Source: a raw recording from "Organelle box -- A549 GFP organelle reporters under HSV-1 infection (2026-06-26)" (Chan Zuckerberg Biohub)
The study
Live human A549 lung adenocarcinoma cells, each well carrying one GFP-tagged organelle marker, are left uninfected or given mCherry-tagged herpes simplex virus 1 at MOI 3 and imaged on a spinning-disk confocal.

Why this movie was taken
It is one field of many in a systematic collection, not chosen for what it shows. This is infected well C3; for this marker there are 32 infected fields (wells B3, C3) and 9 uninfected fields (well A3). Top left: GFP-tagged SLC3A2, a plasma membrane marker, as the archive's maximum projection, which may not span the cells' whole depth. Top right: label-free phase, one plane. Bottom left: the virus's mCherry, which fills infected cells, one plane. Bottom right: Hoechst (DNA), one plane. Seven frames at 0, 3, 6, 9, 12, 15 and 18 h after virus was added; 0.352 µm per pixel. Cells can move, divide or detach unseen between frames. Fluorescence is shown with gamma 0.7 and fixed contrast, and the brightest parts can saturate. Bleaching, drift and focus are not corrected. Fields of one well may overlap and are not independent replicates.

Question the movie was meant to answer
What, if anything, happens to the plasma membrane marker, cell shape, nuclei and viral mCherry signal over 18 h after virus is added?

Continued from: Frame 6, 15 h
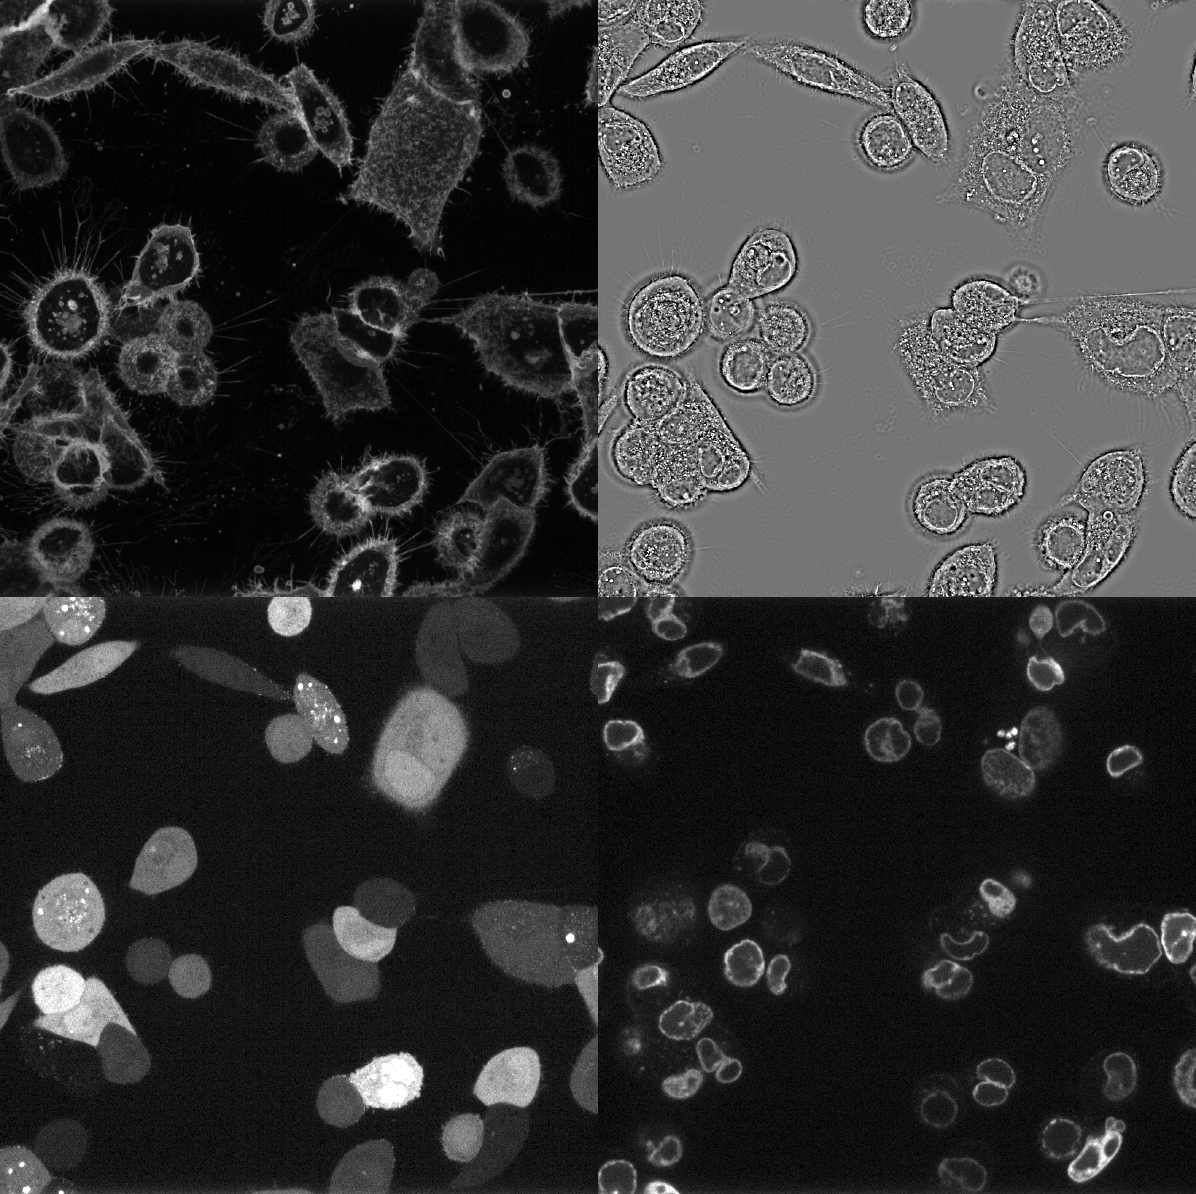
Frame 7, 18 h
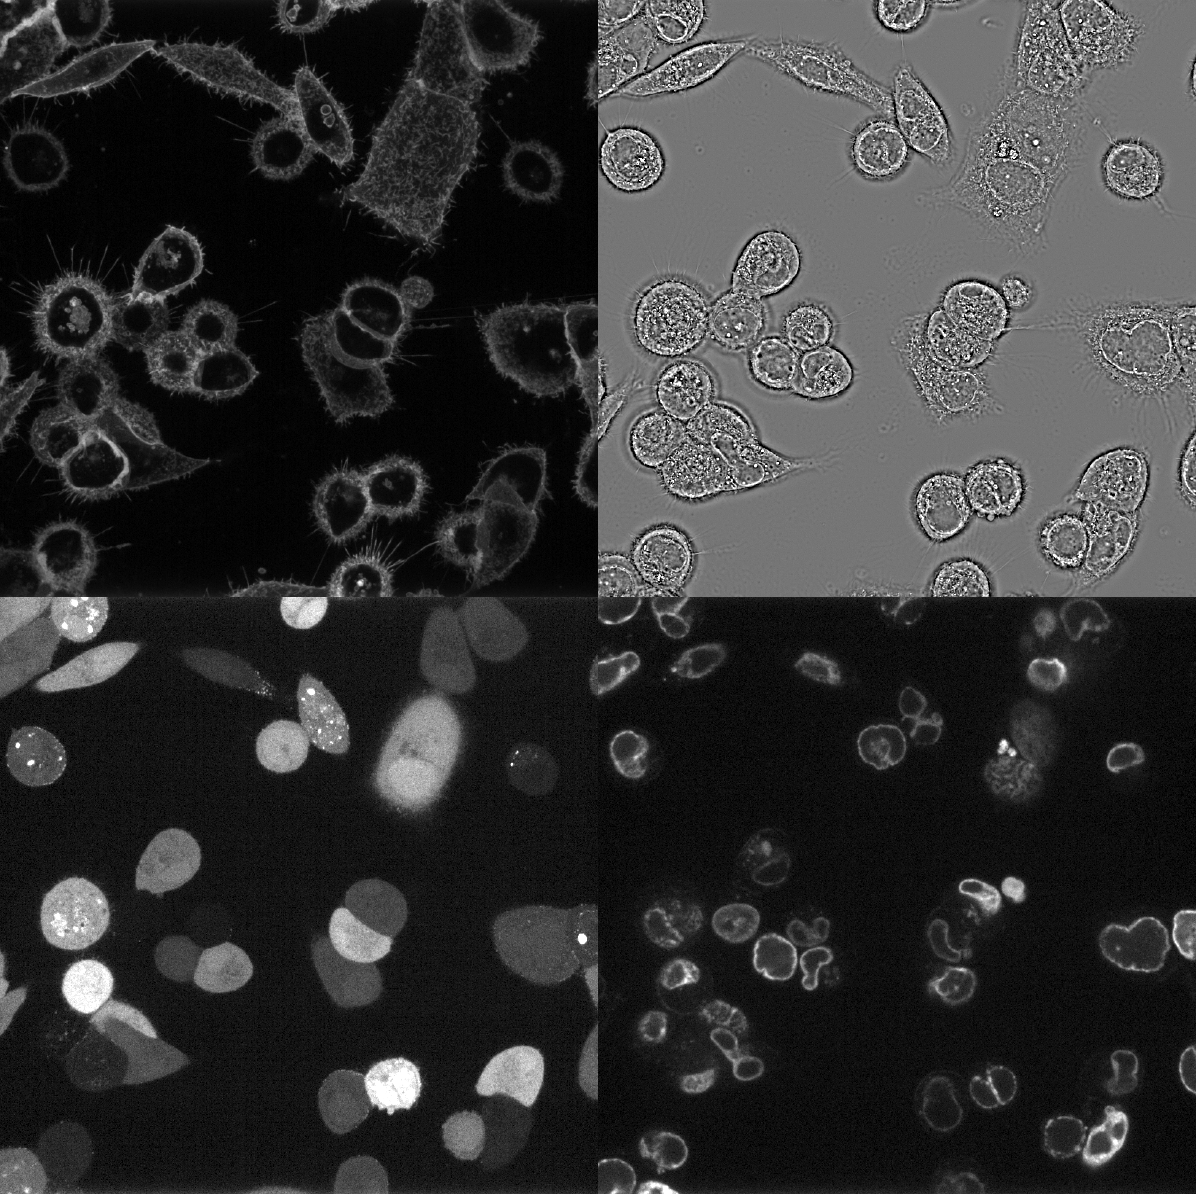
Infection is still progressing cell by cell, without wholesale lysis. The two cells of the compact foursome that lacked clear mCherry are now faintly positive, one plainly and the other barely above background. The latter keeps an evenly Hoechst-stained nucleus without a rim despite being round, so it is probably delayed or poorly productive rather than uninfected, though the signal is too weak to be sure. Essentially every cell in the field now expresses the reporter. The round cell below the upper spindle has brightened clearly.

Shape still changes both ways. The left-edge oval cell and the brightest cell of the lower pair have rounded up, while a dim cell in the lower-left cluster has spread into a long point. The broad cell under the upper pair stays flat, but its lower nucleus has turned coarsely mottled, probably from chromatin remodelling, though focus contributes.

SLC3A2 still outlines the cells, but more weakly: since 9 h the rim signal has dropped by about 30–54% in five tracked cells that kept much of their shape. Three uninfected fields show no comparable loss, so bleaching alone does not explain it; reduced synthesis or internalisation could. Internal bodies look fewer in several cells, and those left in one spindle are larger hollow rings, through fusion, trafficking or a different projection depth. The small body beside the central trio now shows compact, bright DNA, probably a dying cell or fragment.

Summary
HSV-1 uses the host nucleus to express and replicate its genome, and that takeover appears here alongside a collapse of cell spreading. At 0 h the A549 cells form a spread, near-confluent sheet without mCherry. Some have contracted by 3 h and most by 6 h, leaving SLC3A2-positive retraction fibres; covered area falls from about 85% at 0 and 3 h to 60% at 6 h and 40% at 18 h. mCherry is first detectable at 6 h, in about a third of cells, reaches about two thirds by 9 h and nine in ten by 12 h, and then intensifies at very different rates. Chromatin rims around darker nuclear interiors are scattered at 6 h and common from 9 h, consistent with replication compartments pushing chromatin outward. SLC3A2 keeps outlining cells but dims from 9 h, while internal SLC3A2 bodies become prominent between 9 and 15 h and look fewer in several cells at 18 h. Contraction is not one-way: some infected cells respread at 15 and 18 h. A few cells probably die, but there is no wholesale lysis.

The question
With the controls, the movie answers most of it. It clearly shows the sheet contracting, mCherry rising unevenly (6 to 18 h), and chromatin marginating (6 h, then most clearly 9 to 18 h). Two other infected fields, one from a second well, change the same way. Three uninfected fields do the opposite: cells keep spreading until they cover 92–100%, nuclei become more numerous, some cells are mitotic at 18 h, no convincing mCherry appears, and rimmed nuclei are almost absent. Virus exposure is therefore the likely cause, even of the rounding that precedes reporter, though the controls come from one well. SLC3A2 remains at the surface, but rim signal drops by about 30–54% from 9 to 18 h in five tracked cells that kept much of their shape. Uninfected fields show no comparable loss, so bleaching alone does not explain it; whether protein is lost, internalised, no longer made or outside an incomplete projection is open. Focus affects early nuclear comparisons but does not easily explain the repeated rims. Tracking between frames is imperfect.

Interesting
1. Rounding is uncoupled from reporter level. Cells round before detectable mCherry, one bright broad cell stays flat, and some infected cells respread. Early viral proteins or entry itself could drive contraction; handling stress is unlikely because uninfected cells keep spreading. I am confident of the uncoupling, not its mechanism. Compare UV-inactivated-virus wells, imaging every 10 minutes with an immediate-early reporter.

2. SLC3A2 bodies lie over or beside nuclei in several cells, and some become hollow rings from 12 h. They could be endosomes, Golgi-derived membrane or nuclear-envelope structures; in other work, CD98hc is recruited to the nuclear membrane in HSV-1-infected cells and helps virions leave the nucleus (PMC8146395). No continuous SLC3A2 ring around the nuclei is evident here, although the projection could hide one. The bodies' presence is fairly certain, their identity is not. Test with full z-stacks, lamin, Golgi and endosome markers, and SLC3A2 knockdown.

3. mCherry puncta differ between cells. One upper spindle cell is faintly speckled at 6 h and keeps bright puncta to 18 h, the left-edge cell has its brightest ones inside nuclear outlines at 9 and 12 h, and other bright cells look mostly diffuse. They could be aggregates, vesicles or nuclear inclusions; persistence is clear, identity unknown. Stain for ICP8, capsid and lysosomes, and measure exchange by FRAP.

